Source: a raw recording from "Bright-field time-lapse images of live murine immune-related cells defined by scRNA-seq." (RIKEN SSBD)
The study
Single live mouse cells were filmed in bright field, then isolated by an automated cell picker and profiled by single-cell RNA sequencing, which gave each cell its type. One set covers three cell lines (T cell, leukemia, hematopoietic progenitor), apparently imaged as a mixture (inferred from the file name); the other covers primary blood CD4+ T, CD8+ T and B cells.

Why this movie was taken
It is one of many single-cell recordings pairing label-free images with a sequencing-defined type; it was not chosen for any event. This cell was assigned to the T cell line. No treatment, stimulus or control is recorded; medium, temperature and substrate are unknown. Nikon Ti2-E, 20x objective, transmitted light, one focal plane. Grey levels are optical contrast and depend on focus; there is no reporter. 30 frames, 1 min apart, 0 to 29 min. The field is a 32 x 32 µm crop, enlarged 4x from 100 x 100 pixels (0.08 µm per pixel as shown), so fine detail is interpolated. Contrast is fixed; no frames were dropped or averaged. The crop appears to be re-centred on the cell in each frame (inferred), so travel across the dish cannot be read.

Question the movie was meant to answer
What do the outline, size, surface and internal texture of this cell look like over 29 min, and do they change?

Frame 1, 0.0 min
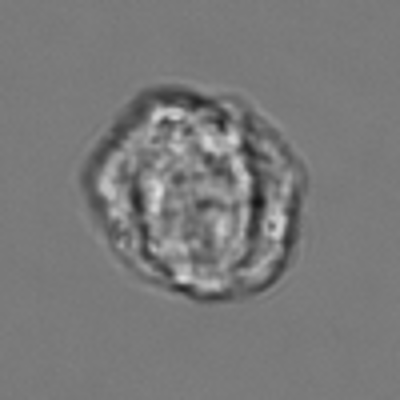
This is a single cell of a mouse T cell line, a cycling lymphoid cell that normally grows in suspension. A membrane backed by a thin actin-myosin cortex encloses a large nucleus and a rim of cytoplasm holding mitochondria, vesicles and other organelles. Cortical tension tends to round such a cell, while local actin assembly or weakening of the cortex pushes out ruffles, lobes or blebs. With no stimulus recorded, the movie asks how far this balance, and the arrangement of the interior, shifts over half an hour in a cell whose identity comes from sequencing.

At the start the cell is intact and about 17 µm across, far larger than a resting blood lymphocyte (roughly 6–8 µm in other work), as expected of a growing line. Its cortex is not evenly rounded: the margin is faceted, with shallow bulges and no long protrusion or uropod, so it shows no clear migratory polarity. Two curved boundaries flank an oval central region about 9 µm wide. This is probably the nucleus, though membrane folds between a central body and side lobes could look similar. Granular cytoplasm surrounds it, including a small ring-like body at one side that may be a vesicle or droplet. Nothing here establishes its cell-cycle stage.

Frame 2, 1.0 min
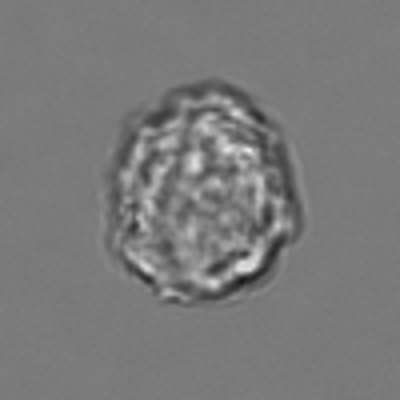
The cell surface reorganises within a single minute. The body narrows from nearly 18 to about 15.5 µm across while its long axis stays near 18 µm, and the broad side bulges give way to smaller scallops, a shoulder on one flank and a small flap at one end. This probably reflects an active cortex, with actomyosin pulling in some lobes while weaker or actin-rich patches push out others. A loosely attached cell rolling to show another side would look similar, and one focal plane cannot separate the two. The smaller outline therefore does not show volume loss.

The two long boundaries beside the central region have broken into short segments, and the ring-like body can no longer be identified. A nuclear envelope would not normally vanish this fast, so the folds-and-lobes reading in my first note gains weight and the 9 µm nucleus becomes less secure, although rotation or a focus shift could also hide it. The cell remains intact and without clear polarity.

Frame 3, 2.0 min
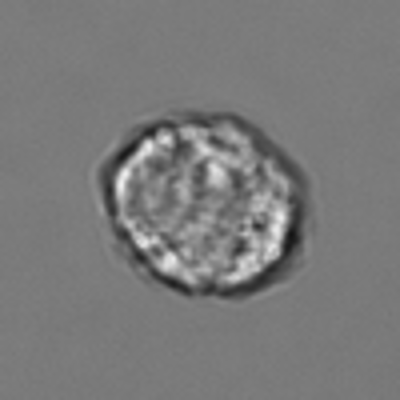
The cell draws in its surface relief and becomes more compact. The flap and shoulder are gone, the scallops have flattened into a few blunt corners, and the long axis shortens from about 18 to 17 µm and now lies roughly across its earlier direction. Actomyosin tension probably reabsorbed the small projections. The switch of long axis could be the cortex relaxing on one axis while tightening on the other, or the loosely held cell turning over. The projected area falls by only about a tenth, which either could produce without volume loss.

Thin, faint margins still extend beyond the bright rim on several sides, probably low ruffles or membrane lying out of focus, so the surface is not fully smooth.

Coarse granules now gather beneath one flank, while the opposite side looks more even. An off-centre nucleus pushing organelles aside would fit, but no complete envelope is visible. Such rapid rearrangement further weakens the fixed 9 µm nucleus I first proposed.

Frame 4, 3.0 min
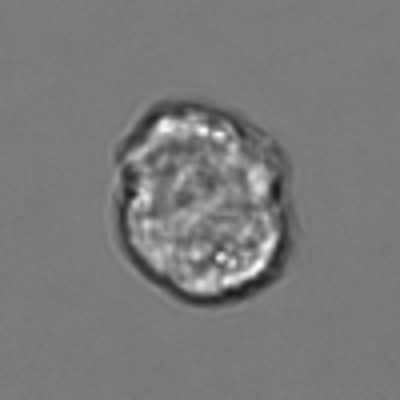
The cell keeps remodelling its surface, and its long axis swings again instead of settling. The outline holds nearly the same proportions, about 17 by 14.5 µm, but its long axis turns by roughly 45° within the minute and comes back to within about 20° of its direction at 1 min. A loosely held cell turning as a body would do this; so would a cortex that tightens on one axis while relaxing on the other, and no inner landmark is clear enough to decide. Two small indentations now face each other across the body, and a thin, low-contrast fold bulges from the shoulder above one of them. Local actomyosin contraction probably pinches the cortex there, while slack or actin-rich membrane is pushed out beside it. The indentations are shallow and unequal, and the fold spans one of them, so they are not evidence of a cleavage furrow.

Inside, the coarse cluster under one flank has dispersed or left focus, and a pair of refractile granules, each just under 1 µm, stands out near one end. They could be vesicles or lipid droplets. No nuclear envelope can be traced, so the off-centre nucleus suggested at 2 min gains no support.

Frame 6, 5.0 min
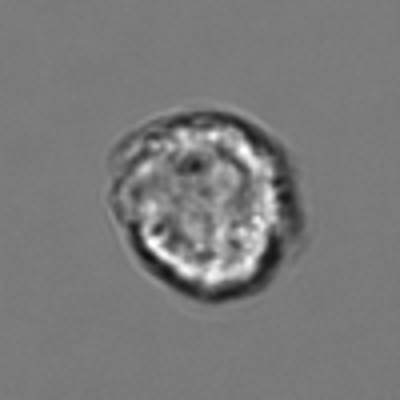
The T cell fills in its waist and becomes rounder, while its surface keeps throwing out folds. The two facing indentations are gone by 4 min and the outline is now about 16 by 14.5 µm, against 17 by 14.5 at 3 min, so they were passing cortical dents rather than the start of division. The cortex probably relaxed there as tension drew in the ends. Thin, low-contrast membrane now stands out along two opposite flanks; one fold began as a small flap at 4 min. Local actin-driven ruffling would explain these, though slack membrane or shallow blebs could look alike.

The refractile pair from 3 min is probably part of a small granule cluster that shifted 1–2 µm toward the nearby flank by 4 min and is fainter there now. If so, the cell has turned only modestly, making active reshaping likelier than full tumbling.

Granules now rim a smoother centre, with a short arc along one side. A central nucleus would fit, but the boundary is incomplete.

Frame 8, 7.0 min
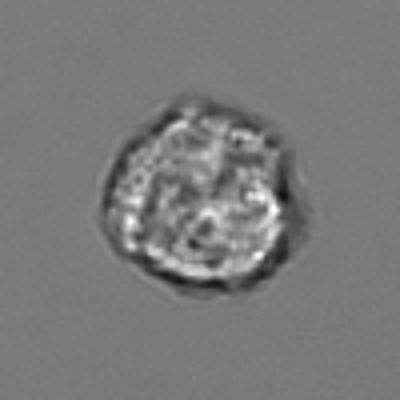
The T cell stays rounded but keeps working its surface, and its interior changes more than its outline. Including the thin margins, it spans about 15–16 µm at 6 min and 16.5 µm at 7 min, so the small rise reflects spread membrane rather than growth. The edge becomes finely scalloped, then by 7 min faint folds project at one end and along a flank that already carried one at 5 min. Ruffling powered by cortical actin probably continues, without settling into a polarised front.

At 6 min a round, sharply bounded body about 2.5 µm wide lies just under the cortex, probably a large vesicle or vacuole. The arc seen at 5 min extends into a hood about 5 µm across, too small to outline a whole nucleus here; it may be a nuclear lobe or a fold. By 7 min neither is clear and granular texture fills the centre, weakening the smooth central nucleus I suggested at 5 min. The rim also loses contrast, so a height change or turn could explain this without organelles fusing or vanishing.

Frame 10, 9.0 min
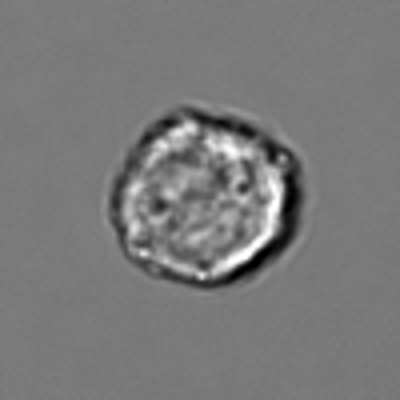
The T cell draws in its loose membrane and becomes more compact and taut. Its span falls from about 16.5 µm to 15.5 µm at 8 min, when thin folds still stand off two opposite flanks, then to about 15 by 9 min with those folds mostly gone. Cortical actomyosin has probably outpaced ruffling. The outline is still blunt-cornered, with a tiny bead-like body at one shoulder, perhaps a small bleb or vesicle. Loss of spread folds explains the smaller outline without volume loss.

At 8 min a ring-like body just over 1 µm wide, probably a vesicle or droplet, lies near one flank. A similar dark-centred body at 9 min sits about 45° farther round, and the steep, high-contrast edge shifts the same way. If these are the same features, the cell partly turned, so rolling deserves more weight than I gave it at 5 min. Fine texture now fills the interior inside a bright rim, but this rim could be refraction from a rounder edge, so the nucleus remains unresolved.

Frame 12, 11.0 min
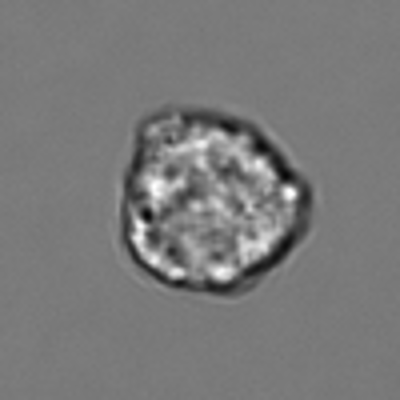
The T cell reverses the tightening of 9 min and again lets out membrane, then partly draws it in. By 10 min a broad, low-contrast lobe bulges about 2 µm along one flank, with a small notch where its edge meets the firmer body margin, and a granular shoulder forms at one end. Local actin assembly or a weakened cortex probably lets the surface expand there. By 11 min the flank lobe has mostly flattened to a blunt corner, but the shoulder persists beside a shallow concavity. The cell still spans about 15–15.5 µm, so this is redistribution of its surface without clear growth.

The shoulder contains granules, so it probably holds organelle-bearing cytoplasm, unlike the clear folds seen earlier. Nested arcs at 10 min resemble the hood at 6 min, but give way to coarse granules and dark spots near the cortex. Such arcs may be folds or nuclear lobes that come and go with rolling or focus; organelles need not have formed. The broad bright inner band of 9 min is also lost, supporting my earlier suspicion that it was mainly edge refraction.

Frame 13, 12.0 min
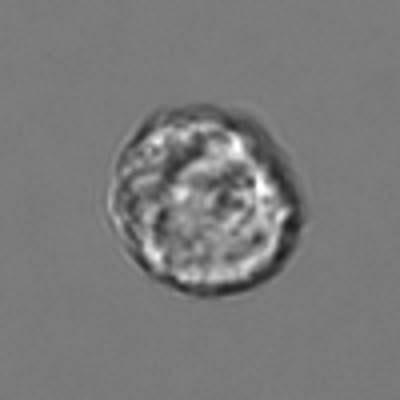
The T cell fills in the concavity beside its granular shoulder, so the shoulder merges into a broad, smooth lobe along that flank. The blunt corner on the opposite side softens, and the span stays near 15.5 µm, so the cell again redistributes its surface without clear growth. The lobe holds granules, which suggests that cytoplasm flowed or was squeezed into it where the cortex was weaker, and its thin, smooth margin would suit a broad bleb. A turn that brought a side lobe into view would look similar. A bright granule under the softened corner may have moved just over 1 µm along the edge, consistent with a small turn.

Inside, a dark, curved band now separates the lobe from a rounded central region about 8 µm wide, bordered by an arc. This could be an off-centre nucleus with organelles crowded beside it, or a fold between lobe and body. The boundary is incomplete, and similar arcs have faded within a minute, so the nucleus remains unconfirmed.

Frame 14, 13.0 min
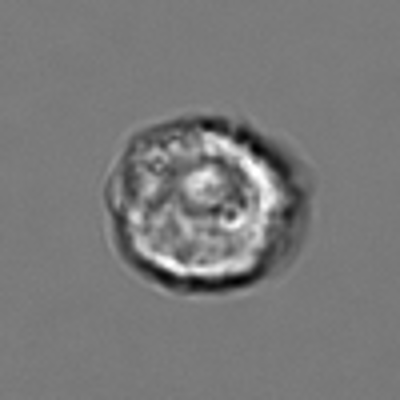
The T cell draws its body in along one axis while letting thin membrane out at the ends of the other. It shortens from about 15.5 to 14 µm, but spans about 16.5 µm across the thin margins: a low-contrast fold stands off one flank by roughly 2 µm, with a smaller flap nearly opposite. Cortical actomyosin probably tightens the body while actin assembly or slack membrane extends these folds. The broad lobe of 12 min has flattened, yet its granule cluster remains and lies only about 1 µm farther inward, as expected if that flank was pulled in. This argues against a large roll over this minute, though a small tilt remains possible.

The arc around the supposed 8 µm nucleus has gone, so that reading loses support. A rounded body about 3 µm wide now stands out centrally, perhaps a nucleolus, vacuole or fold. Beside it, a sharp ring about 2 µm wide is probably a vesicle or droplet. Dark spots lay near there at 12 min, so it may simply have come into focus.

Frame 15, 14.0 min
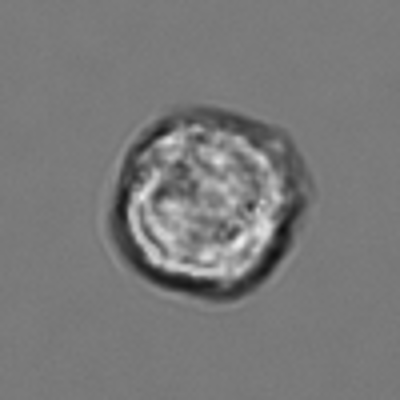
The T cell relaxes the tightening of 13 min and rounds up, while its loose membrane shifts to a neighbouring part of the rim. The short axis grows from about 14 to 15.5 µm and the span across the folds stays near 16.5 µm. The flank that carried the broad fold is now firm and steep-edged, the opposite flap is gone, and a thin, blunt-cornered fold stands out about 50° farther round. Cortical tension probably reabsorbed one ruffle as actin pushed out, or slack membrane filled, another, although partial rolling could carry the same fold round.

The 3 µm central body can no longer be found. A nucleolus would not dissolve in a minute, but it could leave the focal plane if the cell turned or changed height, so its identity stays open. The sharp ring has also gone; either of two dark spots within 2 µm of its place could be the same vesicle. A smooth contour now runs about 1 µm inside the rim along one side. It could be a large nucleus pressed near the cortex, a fold or an edge-refraction fringe; its incomplete course leaves the nucleus unconfirmed.

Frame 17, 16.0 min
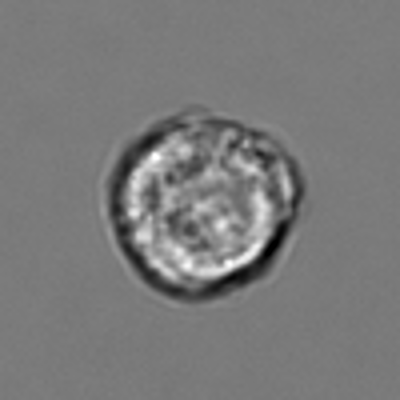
The T cell tightens and then lets its surface out again on the same flank. By 15 min the thin fold is mostly drawn in and the cell is compact, about 15 by 15.5 µm, with a steep, blunt-cornered edge. By 16 min a lobe nearly 10 µm long and 2 µm deep occupies the flank that bore the fold, meeting the firmer margin at a small notch, and a tiny thin cap stands out near its other end. Cortical tension probably won briefly, then the cortex gave way or assembled actin where it had recently done so. A partial roll exposing a side lobe would look similar. The span recovers only to about 16 µm, so growth is not needed.

The lobe contains dark spots and short folded lines, suggesting cytoplasm with organelles or crumpled membrane rather than a clear bleb. The smooth contour of 14 min had gone by 15 min, weakening its reading as a nuclear edge. A new arc now separates the lobe from the main body; it could be a nuclear border or the body's own margin beneath the lobe.

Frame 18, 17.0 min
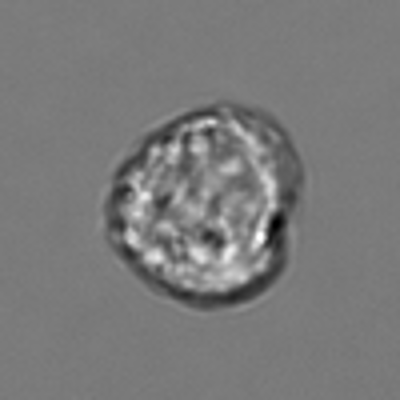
The T cell keeps its side lobe and makes it clearer and better defined, rather than drawing it back in. The lobe remains on the same flank, about 10 µm long and now 2.5 µm deep, but its dark spots and folded lines have mostly given way to smooth, low-contrast contents, and the notch at its end has deepened. Clear contents would suit cytosol filling membrane lifted from the cortex, as in a broad bleb, or a thin actin-rich fold that organelles cannot enter. Its size and duration make an ordinary bleb less likely: in cytotoxic T cells with reduced Arp3, blebs are about 3 µm wide, swell in about 19 s and retract in about 32 s, while control cells show actin-rich lamellipodia instead (PMC7028084). A lobe this broad that is still enlarging after a minute is probably a ruffle or lamella, or an unusually stable bleb, if the two frames show the same lobe. The clear contents weaken my 16 min view of it as organelle-bearing.

The arc at its base has sharpened into a line that runs past the notch beside the body's edge, so it is probably the body's own margin rather than a nuclear border. The opposite flank flattens and the span reaches about 16.5 µm, again without needing growth. Coarse granules now fill the body beneath a softer-contrast rim; a modest turn or height change could contribute, and no nucleus is resolved.

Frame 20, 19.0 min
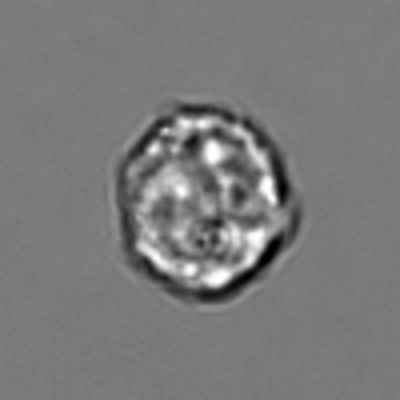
The T cell gives up its broad side lobe and becomes more compact, then lets out a much smaller piece of surface. By 18 min the lobe has flattened to a thin margin and the body is oval, about 14.5 by 17 µm, with a small flap on the opposite flank. By 19 min its long axis is about 16 µm and that flap is mostly gone. Cortical actomyosin probably pulled membrane back onto the body. Such retraction is compatible with either the stable bleb or the ruffle I proposed at 17 min.

At 19 min a smooth cap about 3.5 µm wide stands out roughly 1 µm near the former notch, where the steep rim is interrupted. It could be a small bleb through a local cortical weakness, or a remnant of the lobe.

A cluster of dark spots stays within about 2 µm of its place, and the interior as a whole still matches with a turn of little more than 10°, arguing against a large roll. The interior turns from fine to coarse, high-contrast granules, including a dark-centred body, probably a vesicle; a focus or height change could explain much of this.

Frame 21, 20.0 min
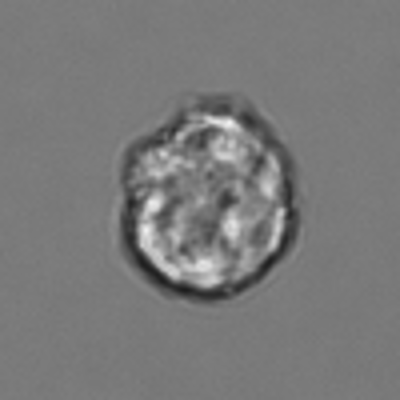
The T cell pulls in or flattens most of the small cap of 19 min and lets out surface elsewhere, roughly a quarter-turn round the rim. A low-contrast cap about 5–6 µm wide now stands nearly 2 µm beyond a sharp arc, probably the body's own margin. Beside it, a shallow concavity leads to a granular shoulder, which ends at a small notch. The body narrows from about 14.5 to 14 µm while its length, including the cap, rises from 16 to 16.5 µm, so redistribution is enough. Cortical tension probably pushes cytosol into weakly held membrane at the cap, as in a shallow bleb, though an actin-rich ruffle would look similar. The shoulder more likely contains organelles.

A dark spot and a bright patch beneath the new cap, and a dark spot nearer the centre, lie within about 1 µm of similar features at 19 min. If they are the same, a large roll did not carry the old cap round. The dark cluster has faded and contrast has softened, so height or focus probably changed too; no nucleus is resolved.

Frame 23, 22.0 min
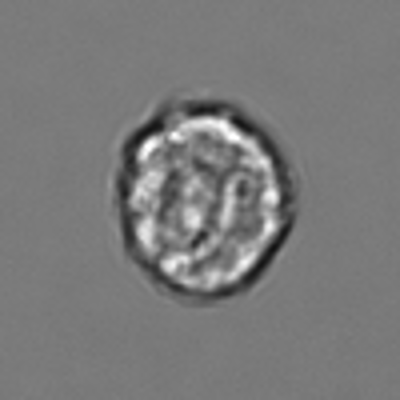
The T cell firms up the cap it let out at 20 min more than it draws it in. At 21 min the cap is slightly lower but broader, spreading along the neighbouring flank, while the granular shoulder gains a steeper margin. By 22 min a dark, steep edge has replaced the cap's faint margin and the concavity has mostly filled, yet that edge lies only about 0.4 µm lower and the cell still measures about 16.5 by 14.5 µm. Cortex has probably re-formed beneath the lifted membrane and held most of it in place while cytoplasm filled in behind; in other cells a new actin cortex assembles at the bleb membrane and can stall its expansion before any retraction (PMC3989058). A ruffle that thickened, or a small change in height, would look similar. Small thin patches remain on the rim.

A dark-centred body, probably a vesicle, can be followed from 20 min, moving just over 1 µm; this argues against a large roll. Beside it, a curved band about 8 µm long now borders an oval central region. It may be part of a nuclear edge or a deep fold, but it is open on the other side and was not clear at 21 min, so the nucleus remains unconfirmed.

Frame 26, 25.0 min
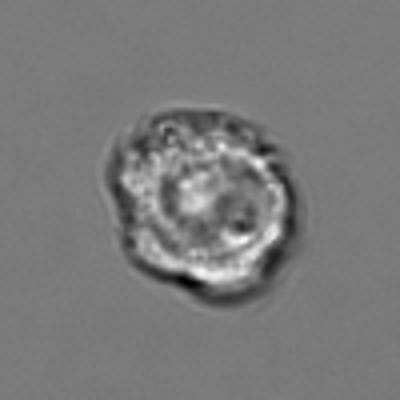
The T cell lets out surface slowly at first, then rearranges more sharply in the last minute. Low folds appear at 23 min, and by 24 min a cap nearly 4 µm wide and about 1 µm high stands beside a shallow notch. By 25 min a broad granular shoulder covers the neighbouring flank, and the opposite side dents beside a rounded bulge. Contracting cortex probably squeezes organelle-bearing cytoplasm into weaker areas. The body first rounds, its short axis growing from about 14.5 to 15.5 µm by 24 min, then becomes oval again, about 17 by 14.5 µm, with its long axis swung by roughly 25°. The outline changes by only a few per cent in area, so redistribution or a turn is enough.

The curved band of 22 min persists, straighter and fainter, to 24 min, one dark spot beside it stays within about 0.5 µm and another within about 2 µm, arguing against a large roll until then. At 25 min neither can be followed with confidence, so the cell may have tipped. A rounded region about 9–10 µm wide is now bordered on most sides, the most complete candidate yet for an off-centre nucleus. Part of its border could still be the body's margin beneath the shoulder.

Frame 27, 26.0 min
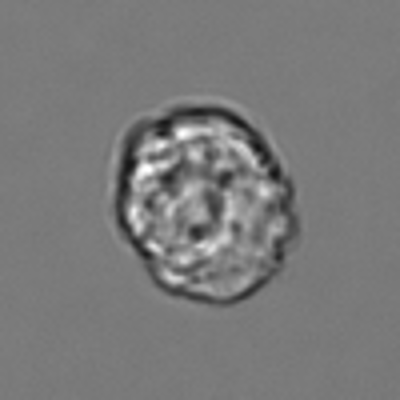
The T cell moves its surface relief to the other side of the body within a minute. The granular shoulder of 25 min is replaced by a firm, steep edge, with a thin fold meeting it at a small notch. The dent on the opposite side fills, and a broad, low-contrast, finely textured lobe now occupies that side and the neighbouring flank, where small bumps roughen the rim. Cortical tension may have drawn in the shoulder and squeezed cytoplasm into a weaker area across the cell. However, the interior changes as thoroughly as the rim and no granule can be followed with confidence, so continued tipping is at least as likely. The span stays near 14.5 by 16 µm, giving no sign of growth or volume loss.

The border of the 9–10 µm candidate nucleus is lost, so that reading weakens. Dark spots and broken arcs now surround a central area about 5 by 6 µm; the arc facing the new lobe could be a nuclear lobe's border, a fold or the body's own margin.

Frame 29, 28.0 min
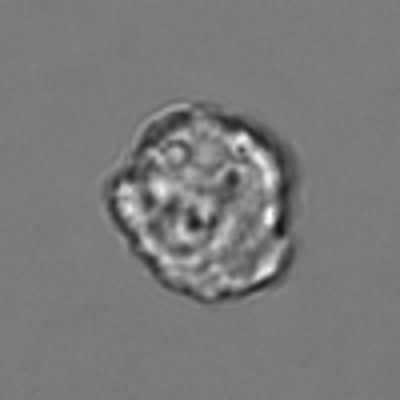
The T cell draws in its rough, broad lobe and then lets membrane out elsewhere. By 27 min that flank has a firm, steep rim, and a sharp notch sets off a small remnant of the lobe. By 28 min the notch persists beside a smooth fold, while a thin cap about 6 µm wide rises across the body, next to a pointed granular shoulder. Cortical tension probably recovered the lobe while weak cortex or local actin assembly released the cap. The span stays near 14–15 by 16 µm, so surface is again redistributed.

Two dark spots, about 5–6 µm apart, each stay within roughly 1 µm from frame to frame. If they are the same organelles, the cell did not roll far, favouring active reshaping over the continued tipping I suspected at 26 min.

A sharp ring about 2 µm wide, probably a vesicle or droplet, appears near the cap; a bright granule lay about 1 µm away at 27 min, so a focus change may have revealed it. The arc facing the old lobe fades, then recurs nearby, keeping a nuclear lobe or fold possible but unconfirmed.

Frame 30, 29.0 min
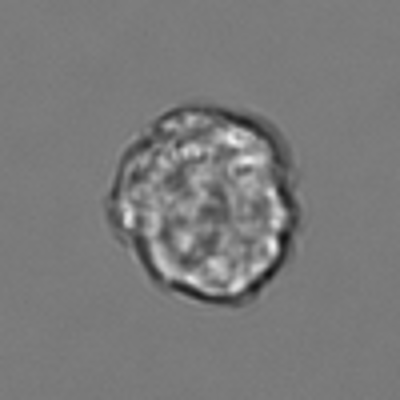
The T cell firms up its rim and fills the thin cap of 28 min. Granules now lie just beneath a darker, continuous margin where the cap was nearly clear, and a shallow notch divides that flank into two low lobes. Cytoplasm probably flowed into the lifted membrane as cortex re-formed beneath it, as in a bleb being recovered, though a small turn could look similar. The sharp notch across the cell has closed, and the pointed shoulder is now a blunt bump. The span stays near 15 by 16 µm.

The ring is lost and a row of granules crosses near its place. One dark spot may have moved just over 1 µm, but its partner cannot be followed, so tipping is not excluded. The mottled centre has no complete border.

Over 29 min this cell stayed intact and constantly redistributed its surface without lasting polarity or division. Its one lasting change came early: the projected area fell by about 15% in the first 3 min, as the edge grew steeper, and then varied by only about 5% either way. That would fit a slightly flattened cell rounding up, though a turn or loss of volume could do the same. Its nucleus was never securely resolved.

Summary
This T-line cell is a membrane over a contractile actin-myosin cortex. Tension probably rounds it, while weak or actin-rich patches let surface out. There is no reporter, so these mechanisms are inferred. The cell began faceted and about 17–18 µm across, lost its broad bulges by 1 min and was about 17 by 14.5 µm with two dents at 3 min. The dents filled by 4–5 min, so they were not a division furrow. In those first 3 min its projected area fell by about 15%, and it then stayed within about 5%: the only lasting change. It alternated between compact (9, 15 min) and folded or lobed. Lobes rose at 10, 12 and 16–17 min, the last flattening by 18 min; caps appeared at 19, 20, 24 and 28 min. The 20 min cap was mostly firmed in place by 22 min, and the 28 min cap had filled with granules by 29. Granular shoulders formed at 11 and 25 min, and surface relief switched sides at 26 min. The interior held its pattern with little turning at 12–13, 18–20 and 22–24 min, and two dark spots stayed put at 26–28 min, so the surface can reshape without rolling. At 8–9 min a partial turn is likely, and tipping may explain 24–26 min. No polarity lasted.

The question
The movie answers this partly. Outline and surface are answered well: the cell stays intact and roughly round but changes every minute, from faceted (0 min) to folded (7, 14 min), lobed (17 min), capped (20 min) and firm-rimmed with low lobes (29 min). Size is answered only as projected area: a loss of about 15% in 3 min, then no trend; volume is unknown. Texture changes so fast that in roughly two thirds of the minutes the interior is no more alike than in frames many minutes apart; focus, height and rotation all contribute. Candidate nuclear borders (0, 12, 25 min) all faded within minutes. One cell cannot show what typifies its type.

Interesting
1. One flank released surface repeatedly: a fold at 14 min, a lobe at 16–17 min and a small cap near the former notch at 19 min. It may have a persistently weak cortex or membrane attachment. Confidence is low to moderate, because rotation could mislead. A second cell of this T line reshaped its edge every minute while a refractile body and a round compartment inside kept their places for at least 26 min, so such remodelling does not need tumbling. Film F-actin, myosin and membrane markers in 3D every few seconds, with and without myosin inhibition.

2. Some protrusions were nearly clear (17, 28 min), others granular (11, 25 min), and the 28 min cap held granules a minute later. Clear ones may be ruffles, or blebs that organelles enter late; granular ones may be displaced cytoplasm. In cytotoxic T cells, blebs seen after Arp3 loss swell and retract within about 50 s, and control cells make lamellipodia instead (PMC7028084), so one frame a minute would skip most blebs, and the 10 µm lobe seen at 16 and 17 min is not typical of them. Confidence is moderate for the difference, low for the cause. Label organelles and cortical actin together and film every 2–5 s.

3. The outline shrank early and never regained its starting area, while its edge became steeper. None of the single cells compared, two of the T line and one leukemia cell, showed a lasting early drop, so this looks particular to this cell rather than a general effect of the start of filming. It could be rounding up from a slightly flattened state, turning or losing volume. Confidence is high for the smaller projection, low for any cause. Measure volume by 3D or quantitative phase imaging, starting at different times after plating.

